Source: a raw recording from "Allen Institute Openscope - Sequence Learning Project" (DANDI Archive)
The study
Head-fixed mice on a running wheel passively watch three 2 s natural movie clips (A, B, C) while a multi-plane two-photon microscope images four visual cortical areas at two depths each. Random-order sessions come before and after training with A-B-C repeated for 50 min. The collection was made to ask whether cortical neurons come to predict a learned sequence, and whether this is common to several areas.

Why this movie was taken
It is one excerpt of many, not chosen for its content, from a training session with no earlier training on record (repeats 309-319 of 500, 31 min in). Awake male mouse 680787, 100 days old, Cux2-CreERT2;Camk2a-tTA;Ai93(TITL-GCaMP6f); anteromedial visual cortex (AM), 167 µm deep. GCaMP6f in upper-layer excitatory neurons brightens when a cell fires. Left: fluorescence. Right: same field as dF/F against each pixel's clip median, 0 to +95%; flickering speckle is noise. Clips change every 2 s without gaps (A at 0.8 s, B 2.8, C 4.8, and so on). The mouse runs throughout, 32-45 cm/s in 3 s means. 142 frames over 59.26 s, about 0.42 s each (4 raw frames averaged), so fast events are blurred; 1.21 µm pixels, smoothed, single plane, motion-corrected by the authors; no bleaching correction.

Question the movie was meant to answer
Which cells in this field change in brightness, when, and does their activity bear any relation to the clip sequence?

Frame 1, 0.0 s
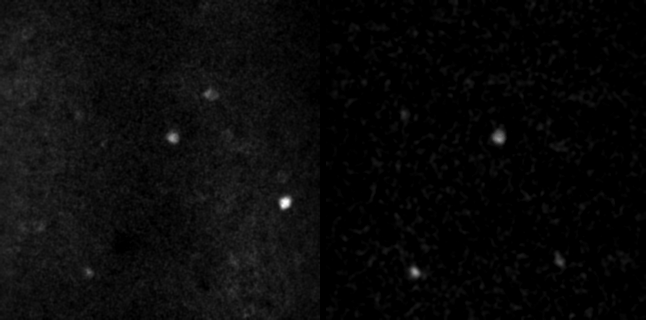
The tissue is layer 2/3 of the anteromedial visual area, where excitatory pyramidal cells combine input from primary visual cortex and other higher visual areas with local recurrent, inhibitory and top-down signals. When one of these cells fires, calcium enters through voltage-gated channels and GCaMP6f brightens within about a tenth of a second, then fades over several tenths or longer after a burst. Firing in this layer is usually sparse, and running is known to change the gain of many visual cortical cells. The experiment asks whether repeated A-B-C clips drive particular cells at fixed moments, and whether experience adds prediction; this single excerpt can show at most the first.

Clip C is on screen now, 0.8 s before A, and only a few cells are active. Two somata, one near the centre and one in the lower left, stand clearly above their own medians in dF/F, while two others are weakly raised. The brightest soma, on the right, shows almost no dF/F, so it is simply at its usual level; steady firing, high indicator expression or poor calcium handling could each explain that. The remaining tissue is dim and quiet. One moment cannot tie any cell to C, since calcium from earlier spikes may linger.

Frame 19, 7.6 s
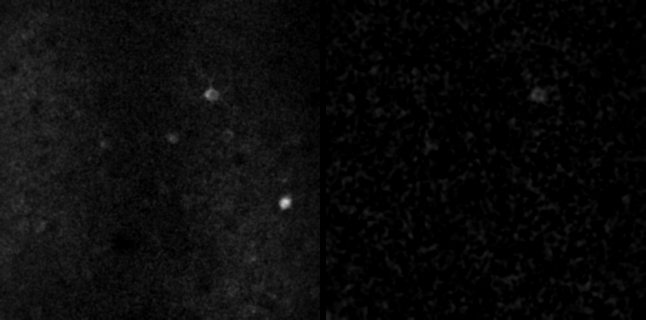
Layer 2/3 activity passes among small, changing groups of cells, as expected of sparse coding. The central cell, already raised late in C, fires much harder about 0.5 s into A, probably a burst, since calcium also lights a thin process, likely a dendrite. It is still high near the end of A, fades through B and is near baseline in C. Yet 0.8 s into the next A it stays quiet, so A alone does not reliably drive it; gain, internal state or recurrent input could differ between repeats.

Other cells take brief turns: one in the lower left 1.7 s into A, its immediate left-hand neighbour 0.6 s into B, one in the upper left late in B, others on the left as C begins, then two in the lower middle and one near the left edge later in C.

The brightest cell on the right is not steady, as the first note allowed: it dims through A to roughly half its median, bursts about 1.0 s into B with its dendrites lit, peaks in C and is lower again in the next A. That fits clip-related modulation, but so few cycles cannot exclude spontaneous fluctuation.

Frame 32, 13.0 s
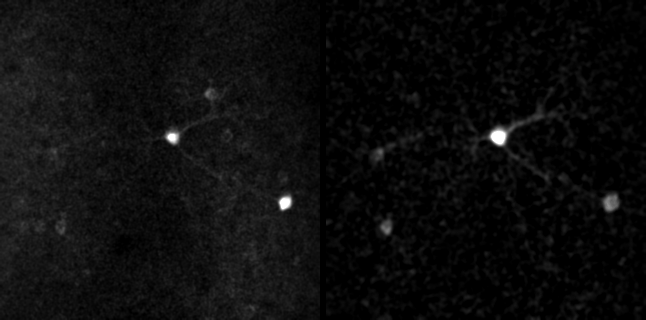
The central cell fires strongly around the switch from C to A: it is at baseline 1.4 s into C, about 60% up with lit dendrites at the last sample before A, and at its brightest yet 0.2 s into A. Calcium fills its soma and several dendrites, probably because a burst of spikes propagates back into them. It was also active around the C-to-A switch at the start, but was quiet 0.8 s into the next A and then rose weakly 0.9 s into B, so any tie to this moment is unreliable. The averaging blurs whether firing began in late C or with A, so this could be a visual response, a coincidence or, much less certainly, anticipation.

The right-hand cell bursts late in A, also lighting its dendrites, stays mostly raised through B into C with dips, falls near its median late in C and rises again as A starts. Such prolonged, uneven elevation suggests renewed firing rather than slow decay, and the late-A burst weakens the earlier suggestion that this cell dims in A and peaks in C.

Other cells take brief turns: a left cell late in A, though not the lower-left one that fired there a cycle earlier, which is silent; that cell's left-hand neighbour, again early in B but weaker; others in early C, and two more on the left as A returns.

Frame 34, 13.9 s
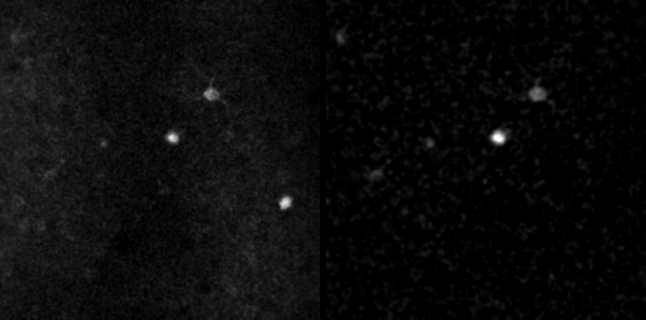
The central cell has stopped its strong firing, or nearly so, and is clearing calcium. Its dendrites lose their signal within about 0.4 s, while the soma is still well above its median 1.1 s into A. Thin dendrites have a high surface-to-volume ratio, so pumps can empty them faster than the soma, although their weaker signal also sinks into the noise sooner. A few further somatic spikes cannot be excluded.

The right-hand cell drops back to near its median, so its rise at the start of A was brief, unlike its long elevation through B into C. The two left cells fade just as quickly, suggesting only a few spikes each.

A different pyramidal cell, just above the central one, now fires about mid-A, lighting its soma and the stubs of its dendrites, and a few cells or processes on the left brighten weakly. Activity thus changes hands within one clip, which could reflect different preferred movie features or spontaneous firing; repeats must decide.

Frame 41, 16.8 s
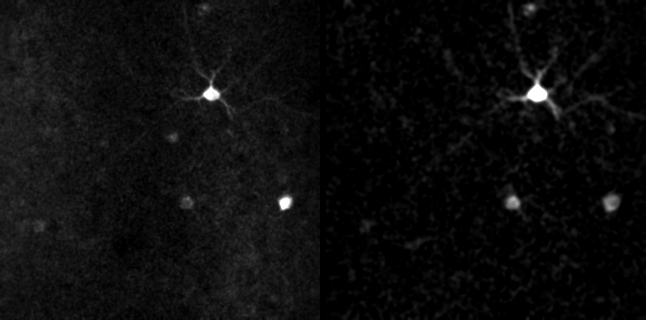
The cell just above the central one fires a strong burst around the B-to-C switch: it is only weakly raised 0.4 s earlier, then calcium fills its soma and long dendrites, consistent with spikes propagating back into the arbor. Averaging makes it impossible to say whether the spikes came in late B or with C. Its weaker mid-A response had already gone, so this is a new event.

A lower-left cell switches on 1.5 s into A, peaks just before B and fades in B. The same cell fired late in the first A, but in the second A it was silent and a different left cell was active instead. It is still the best candidate so far for clip-locked firing, though one that misses cycles.

The right-hand cell stays near or below its median late in A, so its earlier burst there was not reliable. It fires in mid-B, its dendrites lighting before the soma peaks; elevation in B has now recurred three times, with variable onset.

The central cell declines smoothly to near baseline by mid-B, probably calcium clearance plus some dwindling firing. Other lower-middle cells take brief turns.

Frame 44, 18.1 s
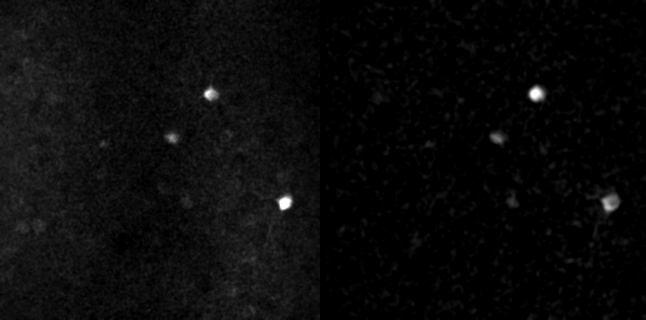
The cell just above the central one has stopped its strong firing, or nearly so, and is clearing calcium. Its distal dendrites lose their signal within 0.4 s, the proximal stubs over the next second, while the soma is still high 1.3 s into C. This order matches the central cell's earlier recovery, although weak dendritic signal also disappears into noise first. The lower-middle cell fades gradually too.

The central cell begins to rise about 0.9 s into C and is clearer at 1.3 s, well before A. It was also raised at this phase of the first C and rose late in the third, but stayed near baseline in the second. This onset cannot be a response to A; late-C content, anticipation or spontaneous firing remain possible.

The right-hand cell falls to near its median by 0.9 s into C, then fires again, lighting a thin process, probably a dendrite. Such repeated bursts across clips argue against tuning to B alone. An upper-left cell is only briefly and weakly active.

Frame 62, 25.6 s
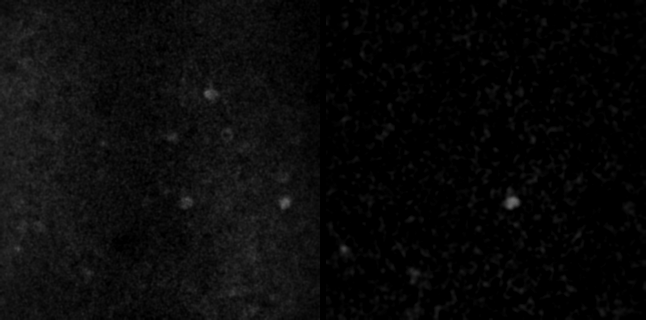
The lower-left cell gives the strongest hint yet of clip-related firing: it is silent 0.5 s into A, bright by 1.4-1.8 s and back near baseline by mid-B. It has now fired late in three of four A clips, missing only the second, which fits a movie feature that often drives it, though a few cycles cannot exclude chance.

A lower-middle cell is raised from late C into early A in two successive cycles, making it another candidate.

The central cell's late-C rise is almost gone before A appears, and it stays quiet around the next C-to-A switch, weakening anticipation as an explanation. The right-hand cell peaks early in A, reaches near median as B begins, then sinks far below it through C and into A. Its B elevation therefore fails this time, and its median probably includes frequent firing rather than a true resting level.

Another cell beside the central one fires in early to mid-B, its dim centre consistent with GCaMP6f excluded from the nucleus. Almost no cell is active 0.3 s into C, but by 0.7 s a different lower-left cell fires strongly, fading before A.

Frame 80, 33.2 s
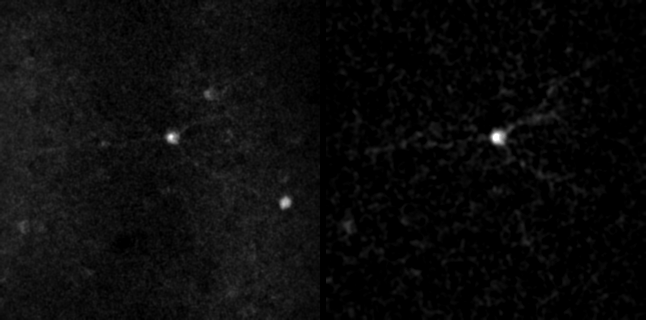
The right-hand cell fires through most of B and C, in several bursts. Starting from about half its median level, its soma rises steeply as its dendrites light at B's onset, dips at the switch to C, then reaches a peak about 0.5 s before A and is back near median 1.1 s into A. Such a long elevation needs continued spiking, and the last cycle showed the opposite, sinking through C, so it has no reliable link to the clips. Its dF/F begins as a ring and later fills in; probably cytoplasmic calcium rises first and a slower nuclear signal follows, because its centre is not dim in fluorescence.

The central cell bursts around the A-to-B switch: it is at baseline as A ends and has several long dendrites lit 0.4 s into B. Its earlier strong bursts came around A's onset, so a fixed preferred moment now looks unlikely.

The lower-left late-A cell fires again 1.7 s into A, and its left-hand neighbour follows 0.5 s into B, the same order as in the first cycle; in the next A it is almost silent, while a different lower-left cell fires from mid-A. An upper-left cell rises late in B, as it did in the first cycle. The lower-middle cell fades after early A and is quiet at the following C-to-A switch, weakening its candidacy.

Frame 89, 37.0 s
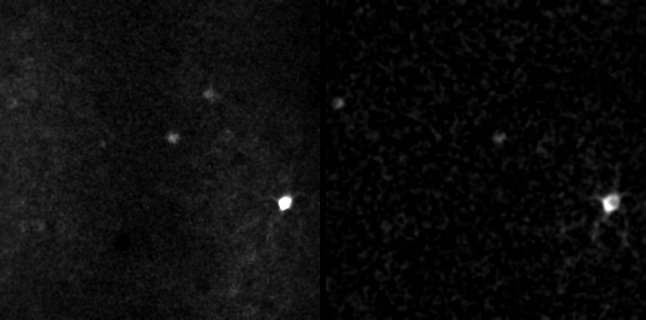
The right-hand cell fires a strong burst around the C-to-A switch: it is well below its median 1.3 s into C, its dendrites and somatic rim are already lit at 1.8 s, and 0.2 s into A its soma and several proximal dendrites are full of calcium, as expected if spikes propagate back into them. Firing therefore probably began before A could drive it. Its dF/F ring with a dimmer centre fits the earlier idea that the nuclear signal lags. This cell has been raised near A's onset in several cycles but not all, sometimes peaking before A, so it still has no reliable link to the clips.

The central cell peaks in mid-B and loses its dendritic signal within about a second. Its soma does not simply decline: it holds and slightly brightens 0.5 s into C before falling, so a few new spikes probably interrupt clearance.

Other cells take brief turns: a lower-left cell in late B, a cell at the top edge as C begins, a left cell and another lower-left cell 0.5 s into C, a lower-middle cell weakly later, and a left-edge cell 1.8 s into C, the phase at which it fired in the second C. Left cells also fired in early C before, so a movie-driven response remains possible.

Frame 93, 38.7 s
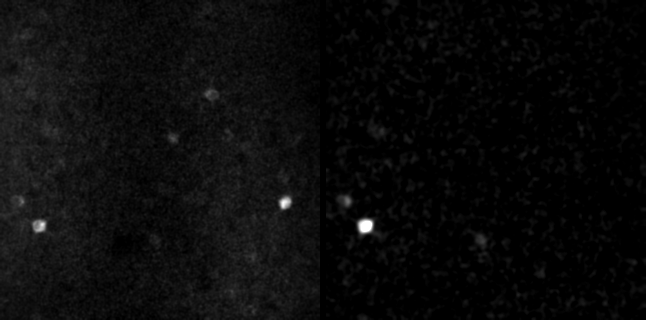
The lower-left cell fires strongly late in A, the best evidence so far for a clip-related response. It is silent 1.0 s into A, raised at 1.4 s and beyond the dF/F display limit at 1.9 s; a climb this steep needs continued spiking. It has now fired in five of seven A clips, missing the second and sixth, and each time it first rose 1.4-1.7 s into the clip, so its timing is steadier than its occurrence. It begins before B appears, so B cannot trigger it. A feature late in A is the simplest drive, but A always precedes B here, so anticipation cannot be separated from it; random-order sessions could do that. A left cell just above it also rises weakly just before B, perhaps from shared input.

The right-hand cell loses its dendritic signal within 0.4 s and returns to its median by 1.0 s into A, so its burst was brief. The central cell finishes its decline, leaving almost no cell active in mid-A. A lower-middle cell then fires briefly, fading before B.

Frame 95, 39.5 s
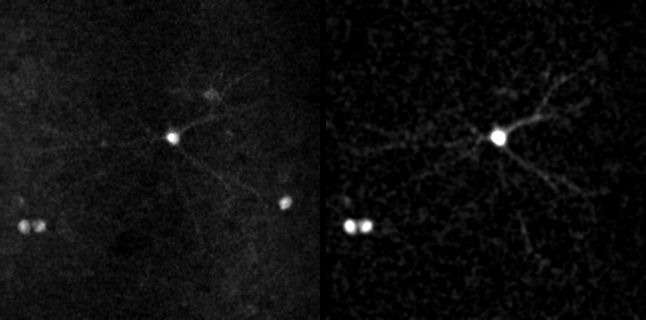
The central cell fires a strong burst in early B: it is only weakly raised 0.3 s into the clip, and 0.4 s later calcium fills its soma and long dendrites on several sides. These are probably basal dendrites lying near the imaging plane, and their joint lighting suggests spikes propagating back through the arbor rather than one locally active branch. This cell also burst around the A-to-B switch last cycle, so a link with that transition becomes possible, but its earlier bursts near A's onset still argue against one fixed preferred moment.

The lower-left late-A cell starts to decline, while its immediate left-hand neighbour rises weakly at 0.3 s into B and strongly by 0.7 s. The neighbour also fired 0.4-0.6 s into the first, second and fifth B, in the first and fifth after its partner's late-A firing. This repeated order, late A then early B, could reflect successive movie features or shared input; chance is becoming less likely. The left cell just above them peaks just after the switch, then fades. The right-hand cell stays near or below its median.

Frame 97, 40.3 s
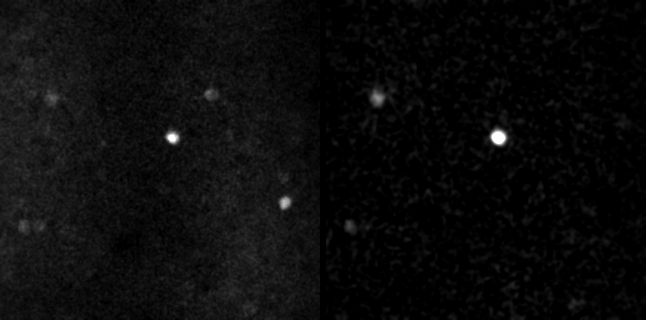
The central cell has stopped its strong firing, or nearly so, and is clearing calcium in the same order as after its earlier bursts. Its distal dendrites lose their signal by 1.1 s into B and the proximal stubs 0.4 s later, while the soma stays beyond the dF/F display limit, so its own decline is partly hidden.

The lower-left pair falls much faster: both drop from the display limit to weakly raised within 0.4 s, and by 1.5 s into B one is near its median and the other only slightly above it. Such a steep, shared fall means both largely stopped firing at about 0.7 s into B. Their onsets were staggered but their offsets coincide, so the movie losing its drive or shared inhibition could have silenced both; chance remains possible.

An upper-left cell starts firing late in B, with faint processes beside its soma. The same cell rose late in B in the first and fifth cycles and weakly in early C of the third, staying quiet in the others, so late B into early C is its usual phase, though it misses cycles.

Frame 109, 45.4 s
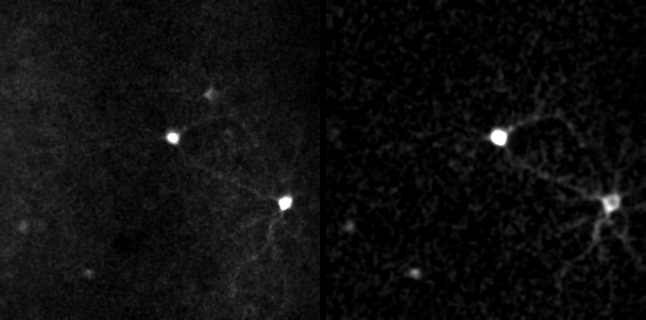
The central cell fires two new bursts. The first is already full, with lit dendrites, 1.6 s into C, having been in decline 0.4 s earlier, so A's onset cannot have caused it. The second starts about 1.8 s into A and by 0.6 s into B lights more of the arbor. The cell has now burst near the A-to-B transition in three successive cycles, so that link gains support, though firing near A's onset also recurs and no single phase suffices.

The right-hand cell peaks moderately in C, falls well below its median through A, then bursts alongside it in B, with calcium filling dendrites all round its soma. Shared input could explain this coincidence; their overlapping arbors do not show a synapse.

The lower-left candidates weaken: the left-hand neighbour fires strongly 0.8-1.2 s into C, off its usual phase, the late-A cell stays silent through this A, and the neighbour then rises only weakly 0.6 s into B. Another lower-left cell fires as B starts.

The cell just above the central one fires briefly about 0.9 s into A, near the phase of its earlier mid-A event and of a weaker rise in the second A, still only three cases.

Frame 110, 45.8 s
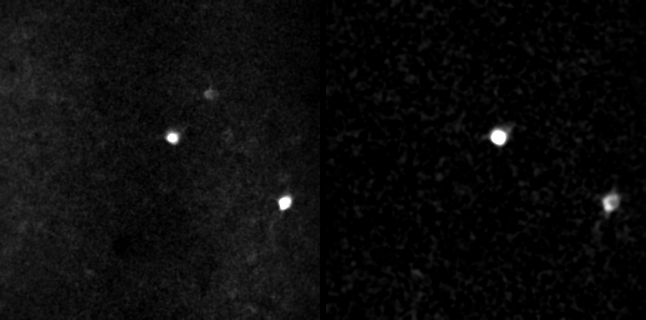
The central and right-hand cells have both stopped their strong firing, or nearly so, and are clearing calcium together. By 1.0 s into B their distal dendrites are lost in the noise, leaving only proximal stubs, while the central soma stays at the dF/F display limit and the right-hand soma dims only slightly. This repeats the dendrite-first recovery seen before; some continued somatic spiking is possible.

The central cell's dendrites also lit by 0.7 s into B and faded by 1.1 s in the last cycle, so the end of its burst now matches in phase twice, modest support for a feature early in B. The right-hand cell did not join it then, so their shared timing may be coincidence. Two weakly active lower-left cells fade too, perhaps as a common drive ends.

The right-hand cell's dF/F centre remains dimmer than its rim; because dF/F is relative to each pixel's own baseline, nuclear exclusion of GCaMP6f alone would not explain this, favouring a smaller or slower nuclear signal.

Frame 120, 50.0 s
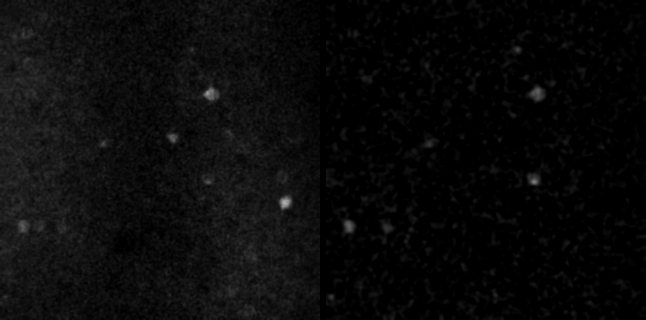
The central cell clears its calcium with no sign of a new burst: its soma falls smoothly from the display limit 1.0 s into B to its median 1.2 s into A. It stays quiet through this C-to-A switch, so its firing there remains unreliable. The right-hand cell drops much sooner, is only weakly raised late in B, rises slightly early in C and then sinks below its median, so the two cells' shared burst did not keep them coupled.

The cell just above the central one fires around the B-to-C switch, lighting dendritic stubs 0.3 s into C, is quiet by 1.1 s, and rises again by 0.4 to 1.2 s into A. Both phases have occurred before, making it a growing candidate for two preferred movie features, though it does so modestly and in only a few cycles.

The upper-left cell is again active from late B into early C, as in three earlier cycles, which strengthens it as a clip-related candidate. The lower-left pair fires weakly and off its usual phase, the late-A cell as A begins and its neighbour in mid-A. A cell between the central and right-hand ones joins in mid-A.

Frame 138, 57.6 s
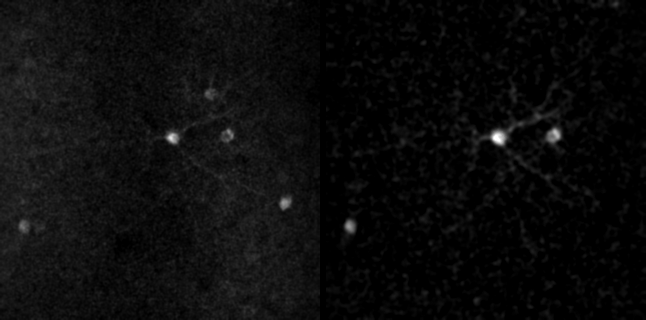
The central cell fires another strong early-B burst, lighting its soma and long dendrites 0.8 s into the clip after lying near or below its median until 0.4 s into B. Bursts lit its dendrites at similar phases in the cycles around 33, 39 and 45 s, but in the intervening cycle it is quiet 0.5 and 1.7 s into B. An early-B feature is a plausible but unreliable drive, perhaps gated by recurrent input or state. The ring-shaped cell beside it fires now too, the same neighbour that fired at this phase of B once before.

In the lower left, the late-A cell fires 1.6 s into A and its neighbour joins 0.5 s into B; both are weak by 1.7 s. Next cycle the late-A cell rises only weakly, 1.9 s into A, yet the neighbour peaks 0.4 s into B. The two cells thus keep separate phases, late A and early B, and either can respond without the other.

The right-hand cell lights dendrites in early B, fires in C, then sinks below its median. A left-edge cell fires 1.8 s into C, its third event at that phase, and a left cell fires late in A.

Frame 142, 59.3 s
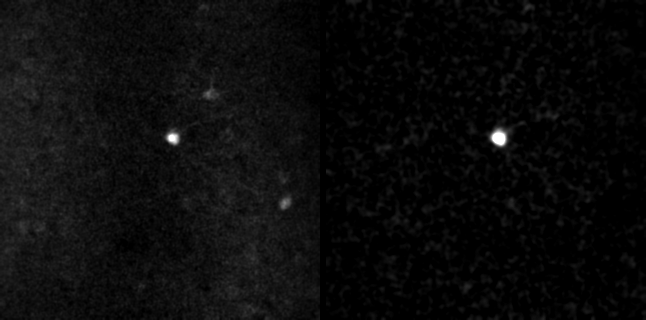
The central cell keeps firing longer than in its earlier early-B bursts, then probably fires again early in C. Its soma brightens further and its dendrites stay lit at 1.2 s into B, whereas they had faded by 1.0-1.1 s before, so burst offset is less fixed in phase than I suggested. By 1.6 s the dendrites have cleared and the soma dims at the B-to-C switch. It brightens again 0.5 s into C with a faint proximal dendrite, which clearance alone cannot produce, so a few new spikes are likely.

The left-hand cell of the lower-left pair falls steeply, from its peak at 0.4 s to near baseline by 1.2 s into B, close to the phase at which this pair fell around 40 s, modest support for a drive that ends in B. The ring-shaped neighbour fades alongside it, while the right-hand cell stays far below its median.

Across this excerpt, the lower-left pair keeps to late A and then early B, and an upper-left cell to late B and early C, more often than chance would predict, but each misses cycles. The brightest cells hold no reliable phase; prediction cannot be tested here.

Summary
Layer 2/3 pyramidal cells in AM combine visual, recurrent and state signals, and usually fire sparsely; GCaMP6f reports the calcium that enters as they spike. Throughout the movie at most about four cells are clearly active at once, and the active set keeps changing.

The central cell bursts near A's onset (1.3, 13.0 s, and from 42.5 s in late C), then more often around A-to-B or early B (about 33, 39.5, 45.4, 57.6 s), and probably again in early C (59.3 s). The cell above it bursts at B-to-C (16.8 s) and in A (43.7 s), with weaker events in both. The right-hand cell alternates long elevations (about 27-31 s) with brief bursts (37.0, 45.4 s) and ends well below its median. In a lower-left pair, one cell fires late in A (six of ten clips) and its neighbour early in B (seven of ten). An upper-left cell rises in late B or early C in five cycles.

Strong bursts fill soma and dendrites, probably through back-propagating spikes, then calcium clears over seconds. I saw no field-wide synchronous event.

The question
Largely yes for which cells change and when: the central cell (13.0, 39.5, 45.4, 57.6, 59.3 s), the cell above it (16.8, 43.7 s), the right-hand cell (37.0, 45.4 s), the lower-left pair (38.7-40.3 s) and several weaker cells.

A relation to the clips is supported for some of the dimmer cells. The lower-left pair and the upper-left cell align with the A-B-C cycle more than almost any random shifting of cycles would produce (about 2 in 1,000 or fewer). Six of 15 cells pass at 1%, against none of 15 when the same 6 s cycle is imposed on a random-order excerpt of this field from ten days later. The central, upper and right-hand cells do not pass; the central cell's early-B bursts are suggestive only. Even aligned cells miss cycles; in V1, responses to repeated movies are also highly variable across trials (PMC8397750), and one or two spikes often escape detection at this scale (PMC8060029). A fixed order cannot separate a visual response from prediction. In that random-order excerpt the late-A cell again rose late in a minority of A clips, but its largest event came early in B after grey, so this stays open.

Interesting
1. Dendrites lose their signal within about 0.4-1 s after bursts, while somata stay raised for seconds (13.9, 18.1, 40.3 s). Faster clearance in thin processes could explain this. The order is clear, but its cause is uncertain because weak signals reach noise first. Faster imaging, with decay constants fitted after evoked spikes, would test it.

2. The right-hand cell's dF/F starts as a ring, its centre at a quarter of the rim or less, then fills in over about a second and fades last (27-32 s; also 37.0, 45.4 s). Its centre is bright in fluorescence, so the indicator is not excluded there, which favours a delayed nuclear calcium signal that might matter for activity-dependent transcription. I am moderately unsure, since optical blur contributes. Higher-magnification imaging with a nucleus-targeted indicator would test it.

3. The lower-left neighbours fire in order: one from 1.4-1.7 s into A, the other 0.3-0.6 s into B, in the same cycle four times (including 38.7-39.5 s), yet each also fires alone. Successive movie features could drive them separately, or one input could recruit both; confidence in the order is fair, in the cause low. Compare all 500 repeats with random-order clips, then use paired recordings to look for a connection.

